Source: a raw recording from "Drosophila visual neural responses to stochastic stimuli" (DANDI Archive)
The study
The authors image neurons of the motion-detection circuit in the optic lobe of living fruit flies by two-photon microscopy during visual stimulation. They alter ion channel expression in single cell types to ask how the timing of inputs affects the speed tuning of the direction-selective cells T4 (light edges) and T5 (dark edges).

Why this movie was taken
It is one of many recordings, collected to compare manipulated flies with controls. By its label (T4T5_GC6f_Slo), this female is a genetic control: slo overexpression transgene with no target cell type. T4 and T5 express GCaMP6f, brighter when calcium rises. Left: fluorescence. Right: change from each pixel's 25th percentile (dF/F, -40.3% black to +239.6% white). The clip covers 0 to 59.69 s in 195 frames, about 0.31 s apart, each averaging 4 raw frames, so faster events are blurred. Times assume 13 Hz; a header says 3 Hz, taken as an error. It is only the start of the recording (raw frames 1-780 of 12762). Stimulus content and times and the scale are not stored. Stripes or uniform flicker are probably stray stimulus light. Stored frames appear motion-corrected; black margins and jumps may remain. No layer is labelled.

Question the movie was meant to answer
In this control, does calcium in T4 and T5 neurons change during the session, and where and when?

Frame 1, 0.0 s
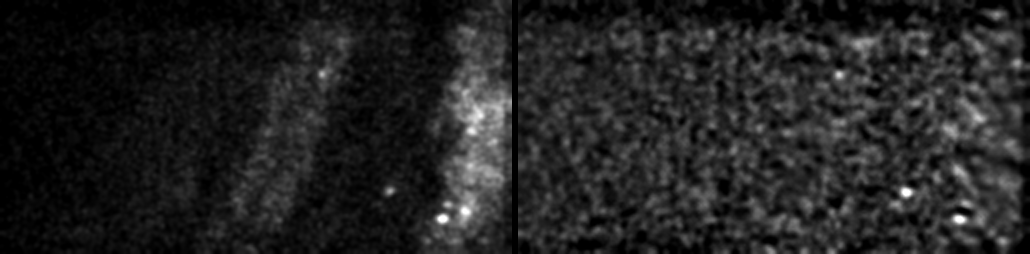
T4 and T5 are the fly's first direction-selective neurons. Other work shows that T4 dendrites in medulla layer 10 gather light-edge input and T5 dendrites in lobula layer 1 gather dark-edge input; the axons of both fill four lobula plate layers, one per motion direction (PMC5582866), and the cell bodies of both lie in the cortex beside the lobula plate (PMC6797552). Each cell compares inputs with different delays from neighbouring points in the visual field, so motion in its preferred direction depolarizes it, calcium enters and GCaMP6f brightens. The study alters ion channels such as Slo, a calcium-activated potassium channel, in single cell types to shift that timing. In this control the slo transgene has no driver, so signaling should be near normal.

At the outset the population looks mostly quiet. Resting GCaMP6f outlines a bright, lumpy band and a dimmer, paired strip separated from it by a dark gap. The band is probably a mass of T4/T5 cell bodies and the strip an arbor layer, perhaps axon terminals in the lobula plate, though the anatomy is unlabelled. In dF/F neither stands out as a whole. Two small spots, at the edge of the bright band and in the gap beside it, and a weaker one on the dim strip exceed their own baselines. They could be calcium in single processes, or brief noise or shifted bright particles; later frames must decide.

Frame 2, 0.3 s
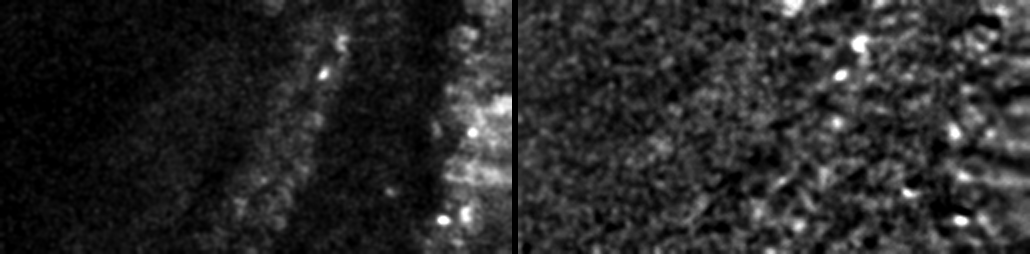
The T4/T5 population shows no clear calcium response over this interval; most of the change is better explained by the tissue sitting slightly differently in the imaging plane. The bright band turns from smooth to grainy and streaked, and its dF/F gains and losses lie side by side, whereas calcium entering active terminals should add signal without matching losses next door. The spot in the gap dims in fluorescence, and in dF/F the spots there and at the band's edge each keep a dark flank. That pattern suits steadily bright processes lying off their usual position, so it weakens my earlier idea that these two were active.

The better candidates are on the dim strip, where the punctum seen at the start brightens in place and a second appears near it along the same edge. These could be single T4 or T5 processes taking up calcium, but a small focus shift could also bring bright varicosities into view. The rest of the strip does not brighten together, so nothing yet indicates a shared visual drive.

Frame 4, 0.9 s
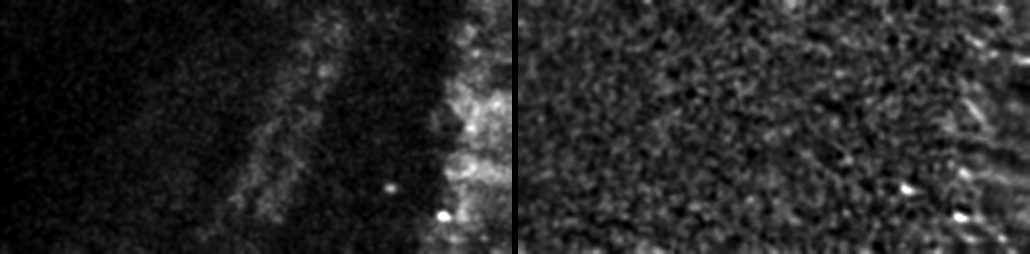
The brief signals on the dim strip subside, leaving the T4/T5 arbors there near baseline. The larger of the two puncta loses most of its dF/F by 0.6 s, and its neighbour, still bright then, is nearly gone by 0.9 s; a weaker third spot along the same edge fades too. Loss within about half a second fits GCaMP6f reporting calcium being cleared from a few processes, and the staggered fading would suit separate cells rather than one shared drive.

The tissue settling back into another focal position remains at least as likely. Over the same frames the strip's two parallel lines become clearer, a compact bright spot inside the bright band disappears, and the spot in the gap brightens slightly. dF/F across the bright band still mixes gains and losses side by side, and the gap and band-edge spots persist above baseline with little change, more like steadily bright, displaced structures than calcium transients. No population response is evident.

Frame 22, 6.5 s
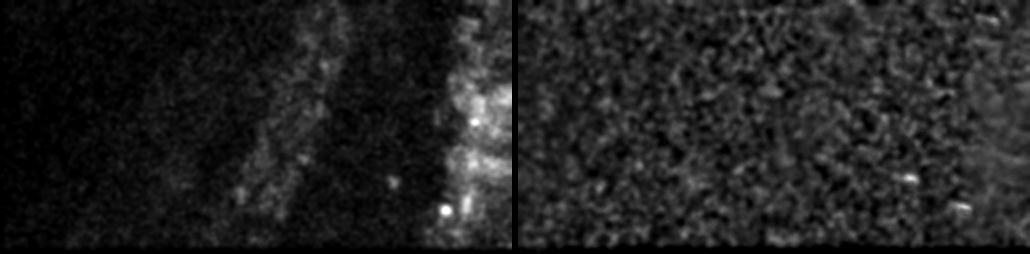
The T4/T5 population stays near rest, with no calcium response shared across the arbors. From 0.9 to 5.5 s the bright band keeps almost the same set of side-by-side gains and losses, including an oblique streak and a spot near its edge. By 6.5 s these are largely gone, just as the tissue image shifts by a few pixels and a blank margin opens at its border. The band is now almost evenly slightly above its baseline. Calcium in many separate cell bodies would hardly vanish together at a realignment, so this strongly supports displacement as the source of that pattern.

The band-edge spot stays bright and moves with the tissue, as a steadily fluorescent structure would. The spot in the gap waxes and wanes over successive seconds; small calcium changes in one process are possible, but so is slight focal movement. The paired strip shows no collective rise, and its earlier puncta do not clearly return, so any visual drive has not yet produced a detectable response.

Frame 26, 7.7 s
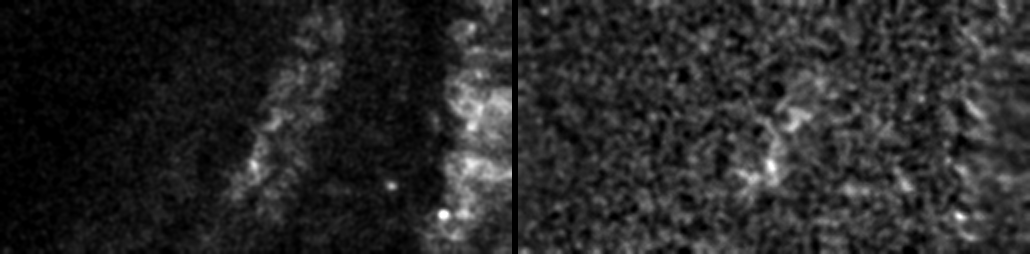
T4/T5 processes in the dim strip now give the clearest candidate calcium response so far, and it favours one of the strip's two lines. Through 7.1 s the strip stays near baseline. At 7.4 s a small focus rises on the line farther from the bright band, and by 7.7 s a patchy stretch along that line exceeds baseline, with matching brighter varicosities in fluorescence. The neighbouring line gains much less.

Several adjoining processes rising within about 0.6 s, without equal losses beside them, suits calcium entering a local group of cells. A moving edge crossing their part of the visual field could do this, and if the lines are separate direction layers, the bias would mean a preferred direction; both are guesses.

The tissue also shifts at 7.4 s, when the blank margin closes and side-by-side streaks return to the bright band. Motion therefore probably explains the band's change and may contribute to the strip's, so persistence or decay in place will be the test.

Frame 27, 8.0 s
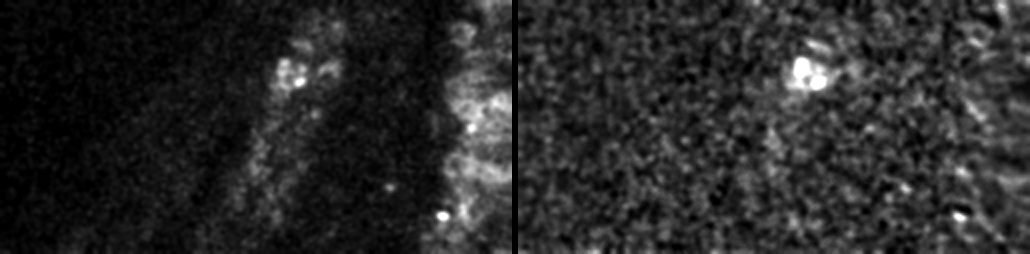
A small group of T4/T5 processes now takes up calcium strongly, giving the most convincing local response so far. Several adjoining varicosities, mostly on the line farther from the bright band, flare within one 0.3 s step and reach the top of the dF/F range. They stand out equally in fluorescence, where that site was only moderately bright before, and no matching loss lies beside them. The strip largely holds its position, so displacement alone is an unlikely cause, though a focus shift is not excluded.

The stretch that rose at 7.7 s has fallen by roughly half, and the new focus lies farther along the same line. Neighbouring columns of the lobula plate and lobula map neighbouring points in visual space, so a moving edge could recruit adjacent cells in turn; two steps cannot separate this from independent local events. The fading fits GCaMP6f decay but could include movement. The bright band's average rises about 6% in the same step. That may be weak calcium in cell bodies, but it is uneven and the tissue has moved slightly, so the strip is the only clear responder.

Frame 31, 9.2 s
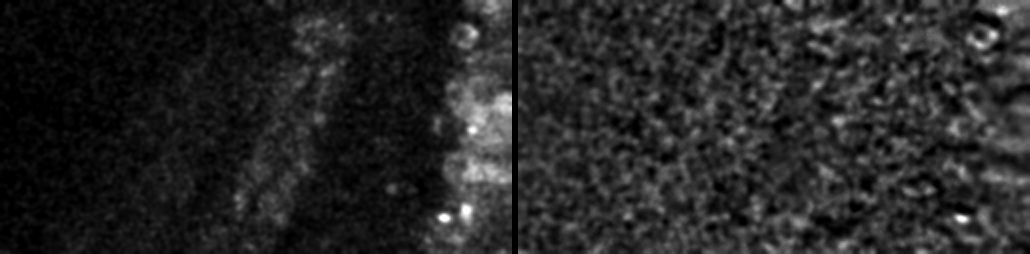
Calcium activity now travels along the dim strip, recruiting neighbouring T4/T5 processes in sequence. At 8.3 s the 8.0 s group is still active while the next group along flares. By 8.6 s the first has fallen to about a quarter of its peak and activity is concentrated farther on, at the edge of the imaged field. That group partly decays by 8.9 s and is near baseline at 9.2 s. With the 7.7 s stretch, this makes a consistent one-way progression, strengthening the idea of an edge crossing the retinotopic map and weakening that of independent events; the stimulus itself remains unknown.

Each group rises within about one step and fades over roughly 0.6–0.9 s, fitting brief depolarization followed by calcium clearance. The strip stays in place, so displacement explains this poorly. The later group spans more of the strip's width, weakening my single-line bias. A spot in the gap beside this end of the strip, distinct from the steadily bright gap spot, rises and falls with it and may be a neurite or terminal of the same cells. The bright band shows no matching wave.

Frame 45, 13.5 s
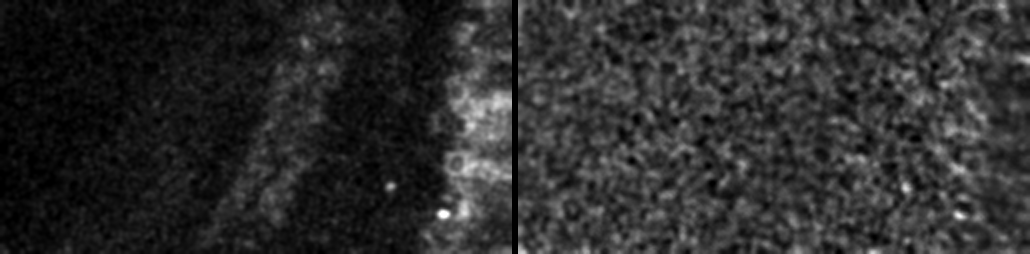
After the travelling wave, the T4/T5 arbors of the dim strip return to rest and stay there, with both lines near baseline in dF/F. The wave was therefore a brief episode, with no repeat in about four seconds.

The visual scene probably changes while they are silent. Between about 9 and 13 s the signal climbs slowly everywhere, even where no labelled arbors lie, which suits stray stimulus light better than calcium. The display thus probably became brighter just after the wave, as if a light edge or pattern had entered it. The cells' silence during this rise suits neurons that need motion in their preferred direction and their part of visual space, and do not simply follow light level.

The bright band still shows no calcium response of its own. Its streaks, and the band-edge spot in dF/F, disappear by 9.8 s as a blank margin opens, then return by 10.8 s, as displacement predicts. The older gap spot flares at 10.8 s, fades, and returns at 13.5 s without strip activity. At 13.5 s the compact spot inside the band also dims, the same pairing as at 0.9 s, which suggests a focal shift.

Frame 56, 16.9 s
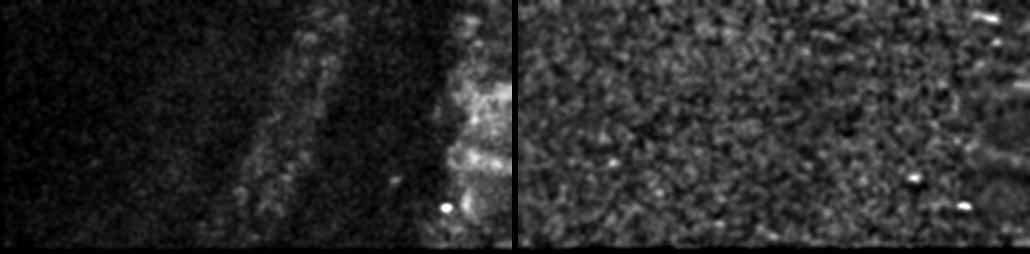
The T4/T5 arbors of the dim strip remain at rest. Both lines keep their resting fluorescence, and neither shows sustained or spreading dF/F. This extends the silence after the wave to more than seven seconds, although the stray-light level stays raised, so steady brightness alone does not drive these cells. A lone speck beside the strip at 15.7 s is not a response.

The gap spot probably reports movement rather than calcium. By 16.9 s it is dimmer in fluorescence than at 13.5 s, yet stronger in dF/F with a dark flank, as a blank margin opens. It had lost its dF/F at 15.1 s, when the compact spot inside the bright band brightened, repeating their opposite behaviour and supporting a focal shift.

The bright band shows no calcium wave. Ring-like profiles within it, clearest at 14.8 s, fit GCaMP6f-filled cytoplasm around dark nuclei and support reading it as T4/T5 cell bodies, where fast synaptic calcium signals would probably be weak.

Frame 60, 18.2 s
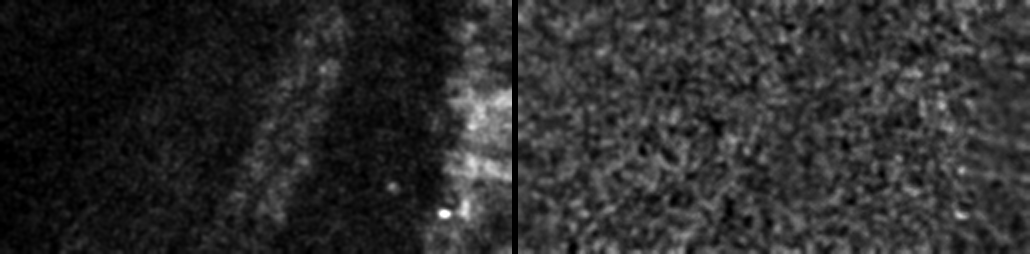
The T4/T5 arbors of the dim strip stay at rest, now about nine seconds after the wave, so no effective drive has visibly returned to these cells. Both lines keep their resting GCaMP6f fluorescence, and neither rises as a group in dF/F. A varicosity that looks brighter on the strip at 17.8 s has no clear dF/F counterpart and does not persist. A speck beyond the strip, in the same frame only, is probably noise.

The gap spot and band-edge spot lose their strong dF/F at 17.2 s, when the blank margin closes. Both are again plainly fluorescent by 17.8–18.2 s, yet barely exceed baseline, so they are steadily bright structures rather than processes taking up calcium. The compact spot inside the bright band brightens at 17.2–17.5 s and then fades as the gap and edge spots strengthen, further supporting a focal shift. The band itself shows no calcium response.

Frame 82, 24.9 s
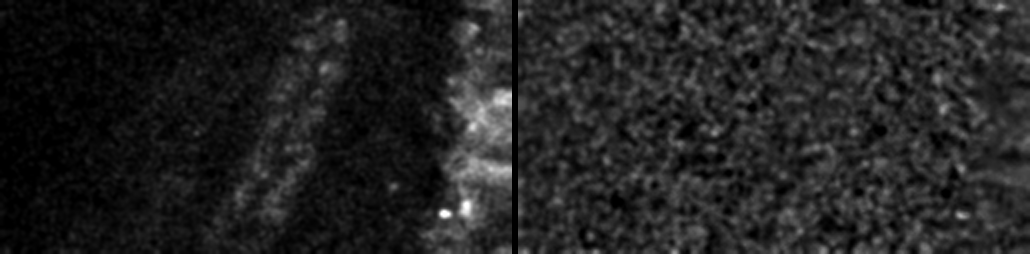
The T4/T5 arbors of the dim strip remain at rest at every moment examined, now almost sixteen seconds after the wave. Both lines keep their resting GCaMP6f fluorescence, and no group of varicosities rises in dF/F or passes activity to its neighbours. These cells probably still lack effective preferred-direction drive, although a flare as brief as those in the wave could fall between the moments sampled.

By 24.9 s the strip's two lines stand out more sharply, but neither gains dF/F. The dF/F field darkens slightly, including where no labelled arbors lie, so less stray light is likelier than calcium falling in the cells.

The gap spot brightens at 22.8–23.7 s and dims by 24.9 s, when a compact spot inside the bright band becomes prominent. This fits the earlier opposite behaviour and a focal shift. The bright band itself shows only weak streaks, with no calcium response.

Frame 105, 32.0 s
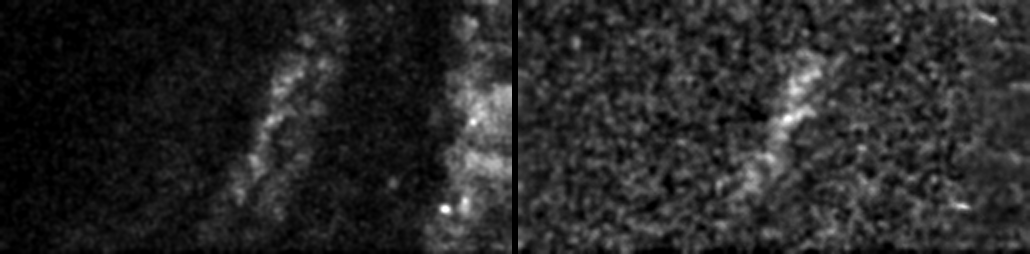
T4/T5 processes in the dim strip take up calcium again, ending a silence of more than twenty seconds, and once more the activity travels. It starts at 31.4 s with a few varicosities at the end of the strip away from where the first wave finished, at the opposite edge of the imaged field. By 31.7 s it has reached farther along, and by 32.0 s a nearly continuous row on the line farther from the bright band is bright in fluorescence and dF/F, strongest toward its leading end. At 30.8 s the strip was at rest. The neighbouring line stays near baseline and no matching losses run alongside, so displacement is an unlikely cause. A faint pattern at 28.3 s, with gains and losses side by side and the gap spot flaring, was probably movement.

This repeats the direction of the first wave, so the row is better read as neighbours recruited in turn, blurred by the frame averaging, than as a broad drive. It also revives the single-line bias I had weakened at 9.2 s. If the lines are separate lobula plate layers, motion in one layer's preferred direction could explain it; if they are other arbor layers, a light- or dark-edge preference might. The bright band shows only displacement-like streaks.

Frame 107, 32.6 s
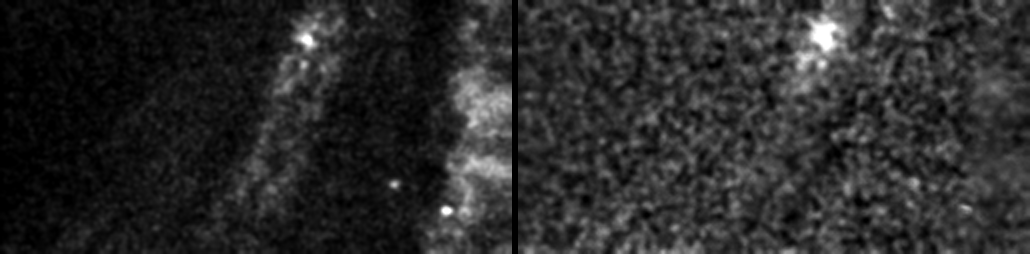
The calcium wave passes on along the dim strip from one group of T4/T5 processes to the next. By 32.3 s the trailing part of the row active at 32.0 s has largely decayed, while a compact cluster of varicosities at its leading end flares strongly. By 32.6 s that cluster has partly decayed and its neighbours, toward the edge of the imaged field, reach the top of the dF/F range and brighten equally in fluorescence. The strip stays in place, so movement explains this poorly.

An edge crossing the retinotopic map remains the likely cause, since activity keeps the direction of the first wave. The line farther from the bright band still dominates, with a smaller rise on its neighbour beside the active cluster, which supports the bias. The bright band shows no travelling wave. Its average rises about 6% at 32.6 s, much as at 8.0 s, but with gains and losses side by side as the compact spot dims and the gap spot brightens, so weak calcium in cell bodies cannot be told from a focal shift.

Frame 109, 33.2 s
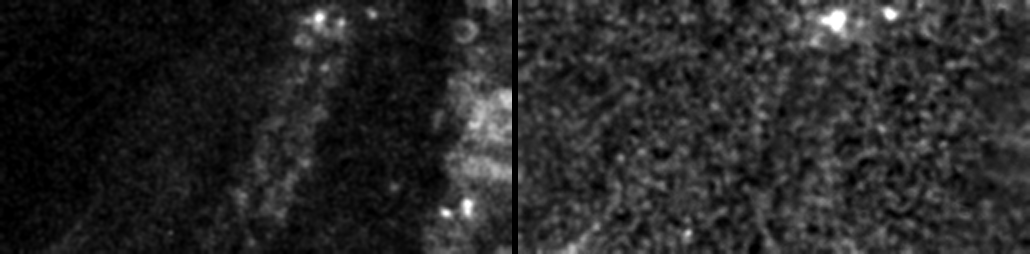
The calcium wave reaches the end of the dim strip that lies within the imaged field, and the T4/T5 processes behind it return to rest. By 32.9 s the cluster that peaked at 32.6 s has weakened to a broad patch, and its trailing neighbours are near baseline, consistent with calcium clearance within roughly 0.3–0.6 s. At 33.2 s a compact group still closer to the field's edge becomes strongly active, continuing the one-way order of the first wave. As then, activity at this end spreads toward the second line, so the single-line bias weakens here.

A separate spot in the gap near this end strengthens from 32.6 to 33.2 s, and might be a neurite of active cells. The last step needs caution: the older gap spot dims while the compact spot inside the bright band reappears, the familiar sign of a focal shift. A clear ring-like profile also emerges there, supporting my cell-body reading of part of that band, which still shows no wave.

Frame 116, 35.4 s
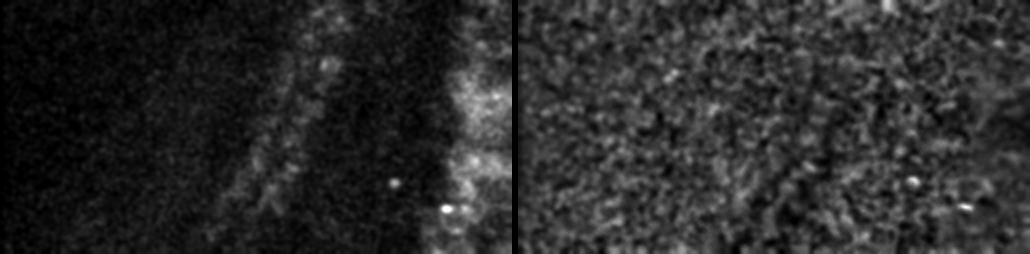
The second calcium wave ends here, and the T4/T5 arbors of the dim strip settle back toward rest. The group near the field's edge falls from its 33.2 s flare to a faint patch by 33.5 s. The ring profile and the compact spot inside the bright band are still present then, so the flare faded without the focus shifting back, which eases my caution about the wave's last step. The separate gap spot near this end fades with the group, as a neurite of the same cells might.

The return is slower than after the first wave. Weak signal lingers at this end for more than a second; the far line rises again by about half over a short middle stretch at 33.8–34.5 s; and small foci on the near line, with the adjoining gap spot, brighten at 34.8–35.1 s. None spreads, but they may be weak late responses. The older gap spot's dF/F rise at 35.1–35.4 s accompanies a tissue shift and is probably not calcium.

Over the stretch both waves covered, each took about 1.2 s, and they came about 24 s apart. Stray light also starts rising around 33 s, as it did after the first wave, so a repeated stimulus is likely.

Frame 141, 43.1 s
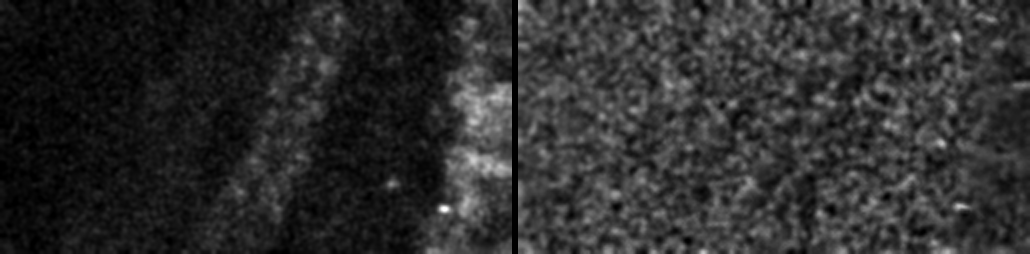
The T4/T5 arbors of the dim strip stay at rest at the moments examined, now almost ten seconds after the second wave ended. From 36.6 to 40.6 s both lines keep their resting GCaMP6f fluorescence and no group rises in dF/F, although stray light has climbed to a second plateau. As after the first wave, a brighter display alone does not excite these cells, so they probably lack effective preferred-direction drive.

The one apparent rise, a patch beside one end of the strip at 41.8 s, is probably movement. Dark losses lie next to it, the strip itself bends toward the patch, and the gap spot flares while the compact spot inside the bright band dims; most of this is gone by 43.1 s. The genuine waves lacked such paired losses. A milder light-dark pairing appeared at the same end at 35.4 s, away from the end where the small late foci had been, so it does not count against them.

The compact spot is still missing at 43.1 s although the gap spot has dimmed, so their opposite behaviour is not strict. The bright band shows no calcium response.

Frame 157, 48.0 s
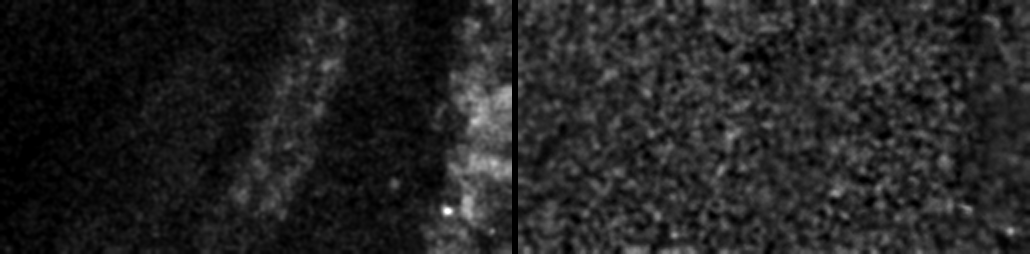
The T4/T5 arbors of the dim strip remain at rest at every moment examined, now more than fourteen seconds after the second wave. Both lines keep their resting GCaMP6f fluorescence, and no group of varicosities rises in dF/F or hands activity to its neighbours. A faint patch near one end of the strip at 44.6 s coincides with a tissue shift and is gone by 45.5 s, so it is probably not calcium.

From about 44 to 48 s stray light falls back across the whole field, as it did at 20–25 s, and again these arbors do not visibly answer the dimming. They may prefer light edges or another direction of motion, but which is a guess. The matching rise and fall of light makes a stimulus repeating about every 24 s likelier; it would next drive these cells near 56–57 s.

The bright spots again behave like structures moving through focus. The compact spot inside the bright band flares at 44.0 s as the gap spot disappears, and by 44.6 s they have swapped. The gap spot's dF/F peaks at 44.6 and 47.1 s come without strip activity. The bright band shows no calcium response.

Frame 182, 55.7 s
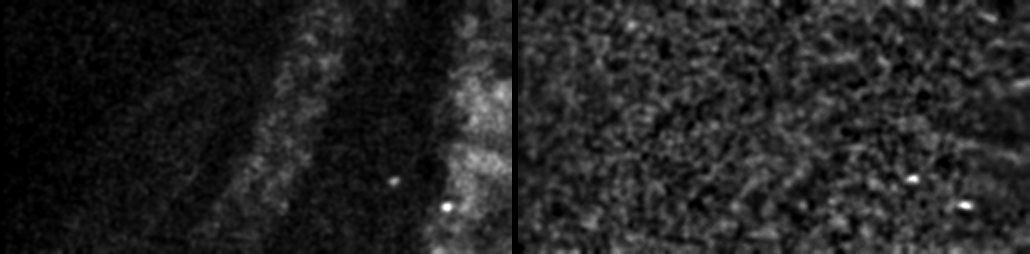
The T4/T5 arbors of the dim strip are still at rest, more than twenty-two seconds after the second wave ended. Both lines keep their resting GCaMP6f fluorescence, and no cluster of varicosities rises in dF/F or passes activity along the strip. At 55.7 s the lines look less separate and faint mottling lies over the strip's lower part, but neither exceeds the surrounding flicker, so this is not a response. These cells probably still lack effective preferred-direction drive, although a brief flare could fall between the moments sampled. The silence neither supports nor weakens my guess of a roughly 24 s repeat, because the next wave would be due only now, near 56–57 s.

The strong dF/F of the gap and band-edge spots at 55.7 s is probably movement: the compact spot inside the bright band, clear at 54.5 s, vanishes as they strengthen, as in earlier focal shifts. The bright band itself shows only displacement-like streaks.

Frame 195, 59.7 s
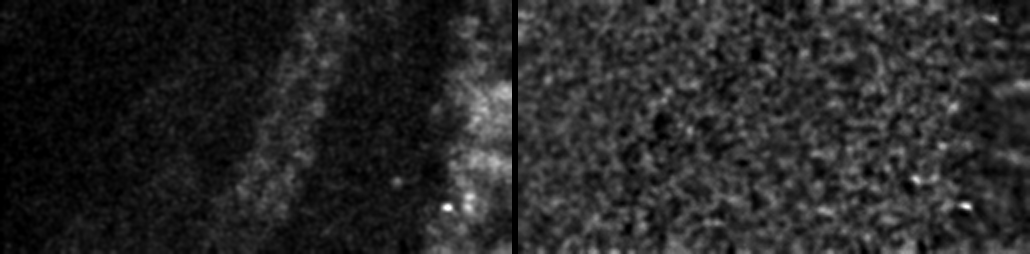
The T4/T5 arbors of the dim strip become active a third time, within the 56–57 s I had guessed, and are back at rest by 57.8 s. A faint rise runs along the middle of the line farther from the bright band at 56.6 s. At 56.9 s a cluster farther on is bright in both fluorescence and dF/F, and by 57.2 s activity has spread toward the field's edge, fading by 57.5 s. Activity therefore again moves one way along the strip, as an edge crossing the retinotopic map would cause, though total far-line activity peaks at only about a fifth of the earlier waves. Weaker drive, adaptation or slow focal drift could explain that.

A patch at the strip's other end at 56.0–56.3 s is less certain, because the tissue shifts, the gap spot flares and losses lie beside it. The later steps are firmer: the compact spot is prominent at both 56.9 and 58.5 s, but the cluster is active only at 56.9 s, so that focal position alone does not create it.

Three episodes 24–25 s apart, each just before a rise in stray light that is visible again here, make a repeated stimulus likely, though its timing is not recorded. Through 59.7 s the strip stays quiet, and the bright band shows no calcium wave.

